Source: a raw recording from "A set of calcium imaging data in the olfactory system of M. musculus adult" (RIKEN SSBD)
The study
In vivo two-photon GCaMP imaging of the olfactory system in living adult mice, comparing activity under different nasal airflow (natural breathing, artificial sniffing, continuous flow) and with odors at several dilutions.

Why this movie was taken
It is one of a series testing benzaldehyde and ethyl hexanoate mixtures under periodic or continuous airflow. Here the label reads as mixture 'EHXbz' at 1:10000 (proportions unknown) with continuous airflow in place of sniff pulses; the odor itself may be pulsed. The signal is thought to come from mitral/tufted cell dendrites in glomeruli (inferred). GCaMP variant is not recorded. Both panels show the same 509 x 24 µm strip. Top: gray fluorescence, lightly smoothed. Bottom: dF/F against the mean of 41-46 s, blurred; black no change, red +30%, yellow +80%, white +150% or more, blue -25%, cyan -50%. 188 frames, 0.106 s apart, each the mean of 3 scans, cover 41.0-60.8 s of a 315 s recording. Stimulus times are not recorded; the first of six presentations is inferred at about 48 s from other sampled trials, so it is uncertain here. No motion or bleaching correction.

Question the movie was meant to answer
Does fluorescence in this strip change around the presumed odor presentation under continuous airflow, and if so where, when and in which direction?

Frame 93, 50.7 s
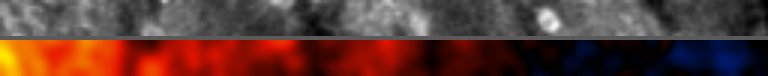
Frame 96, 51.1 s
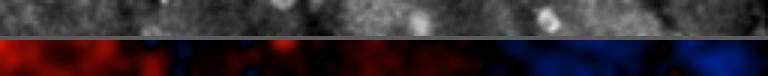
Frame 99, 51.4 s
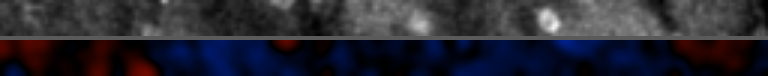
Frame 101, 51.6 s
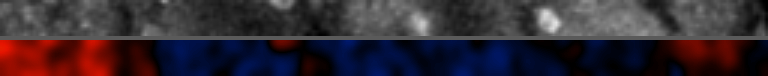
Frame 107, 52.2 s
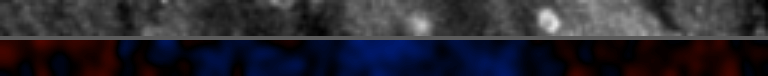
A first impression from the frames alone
A second activation follows the main response in one glomerulus, while the leader stays out. Shown: after falling to about +4%, the first-end glomerulus climbs to about +36% at 51.8 s and is quiet by 52.2 s. This is about twice its pre-odor burst, and the leader, which shared the main response, remains slightly low. Known elsewhere: odor-offset and rebound firing occur in juxtaglomerular cells. Inference: offset, rebound, lingering odor or a large spontaneous burst could cause it. Its confinement to one of two strongly driven glomeruli makes a simple general return of odor less likely.

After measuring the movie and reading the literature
Extra bursts follow odor in one glomerulus
After a brief smell, one of two strongly driven relay points in a mouse's smell center gave one large extra half-second burst; smaller bursts of the same kind also came before the smell, and only one of three related recordings showed a similar run of them, so this is probably irregular burst firing that may or may not be raised by the smell.

The tests that would settle the cause (varied odor duration, all six presentations, receptor-axon imaging, a gas sensor, a breathing trace) cannot be run on these files, and the rate test on this movie alone came out null. What follows is therefore a secure observation with an untested cause.

After the main odor response, the glomerulus at the left end of the strip fires once more. It returns to +3% by 51.4-51.5 s, rises to +35% at 51.80 s and is back at +3% by 52.2 s, while the neighbor that led the odor response stays at -5 to -7%. This is about eight baseline standard deviations and twice the largest of 293 pre-odor values in that glomerulus. The rest of the strip does not move, and the texture that brightens is that of the glomerulus's own odor response (r = 0.77, against 0.20 and -0.15 in quiet windows). No frames repeat. Scan averaging and blur could soften such an event, not make it.

The first reader's account misses that it is one of a family. Bursts of the same texture occur at 41.2 s, before odor, and at 55.1 and 56.2 s. In movie 25, the other mixture label under continuous flow, eight separate bursts follow the odor and one precedes it; no other glomerulus shows such a rise. The first comes at a different delay, unlike a fixed offset response.

Whether odor raises bursting is unresolved. Over the two continuous movies there are 2 events before and 10 after (p = 0.08), and block permutation gives p = 0.06. Movie 25 carries this; movie 27 alone gives 1 before and 2 after, p about 0.5-1.0.

Under periodic flow only 1 event above +10% follows odor in two movies, and the neighbor is more strongly suppressed (-22 to -23% against -5 to -9% over two seconds). But counting by prominence weakens this contrast, and those movies are dimmer, so I make no claim about airflow.

Lingering odor is not excluded. The neighbor is silent during all eight movie-25 bursts, but it is below baseline then, so its silence proves little, and the bursts are front-loaded.

The record contains no paper text, and the probable paper was not found. The nearest work opened reports OFF responses in 2% of responding glomerular regions; mitral off-responses, sniff-driven offset signals, slow glutamate decay and glomerulus-specific basal activity are also known. What remains is one glomerulus that responds to odor and then bursts irregularly: a modest new case of a known kind.

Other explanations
1. Lingering or returning odor reaching only A's receptors (about 28%). For: A outlasts B at the end of the main response; movie 25's bursts are front-loaded, 6 in the first 4.7 s and 2 later. Against: B leads or nearly ties at onset yet is not excited at any of the 8 movie-25 bursts (-0.11 to +0.02). That is weak, because B is below baseline after odor. A burst at 58.26 s is late for washout. Not excluded.
2. Chance large spontaneous burst, rate unchanged (about 25%). For: pre-odor bursts with the same texture; every movie-27 rate test is null. Against: largest A value outside the main response in the four movies; the train in movie 25.
3. Offset or rebound response locked to odor end (included above as a form of the circuit reading; by itself under 10%). Against: variable latency, repeated bursts, A not suppressed beforehand.
4. Artefact (under 3%). Motion, light leakage, repeated frames: tested and excluded. Averaging 3 scans, smoothing and the 4 um blur can soften shape and edges but cannot create a five-frame rise confined to one 73 um glomerulus. No projection is used. The 41-61 s excerpt does limit the test to one presentation.
5. The animal's own breathing: no trace, untestable; no shared rhythm across glomeruli under continuous flow.

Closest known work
Nearest opened: PMC3578271, two-photon imaging in mouse; 2% of 91 responding glomerular regions and 3% of responding juxtaglomerular cells had OFF responses, and for OFF cells the latency followed odor duration. Same: calcium rise after odor at glomerular scale. Differs, and what is left as new: here one glomerulus responds during odor and then bursts irregularly, with bursts also before odor.
PMC4219419 (opened): mitral cells occasionally show off-responses; none in almost 1000 external tufted cell-odor pairs. Differs: cell bodies, no burst trains.
PMC3610170 (opened): mitral/tufted imaging; apparent offset responses in awake mice when sniff bursts occurred. Differs: sniff-driven; here flow is labelled continuous.
PMC8059884 (opened): glutamate input can return slowly to baseline after offset. Differs: slow decay, not discrete bursts.
PMC13116878 (opened): glomerulus-specific basal activity. Differs: basal map, not post-odor.
PMC4941119 (opened): no matching passage. Post-odor 'afterimage' work (Patterson et al., from memory, not found) is a lead only.

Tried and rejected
Motion/focus (registration, bright-cell centroid): no displacement. Repeated frames: none. Spillover or global light change: neighbors flat. Common rhythm: no dominant shared peak in continuous movies; the same periodogram finds the 1.7 Hz sniff rhythm in B, C and E of the periodic movies. Fixed offset latency: not supported. Rate increase in movie 27: null by counts and blocks. Rate change in periodic movies: null (p = 0.92 and 0.78). The block permutation does find the clearer case, movie 25. Gray-panel dF/F is about three times the color values because the display floor is unknown, so only color values are used.

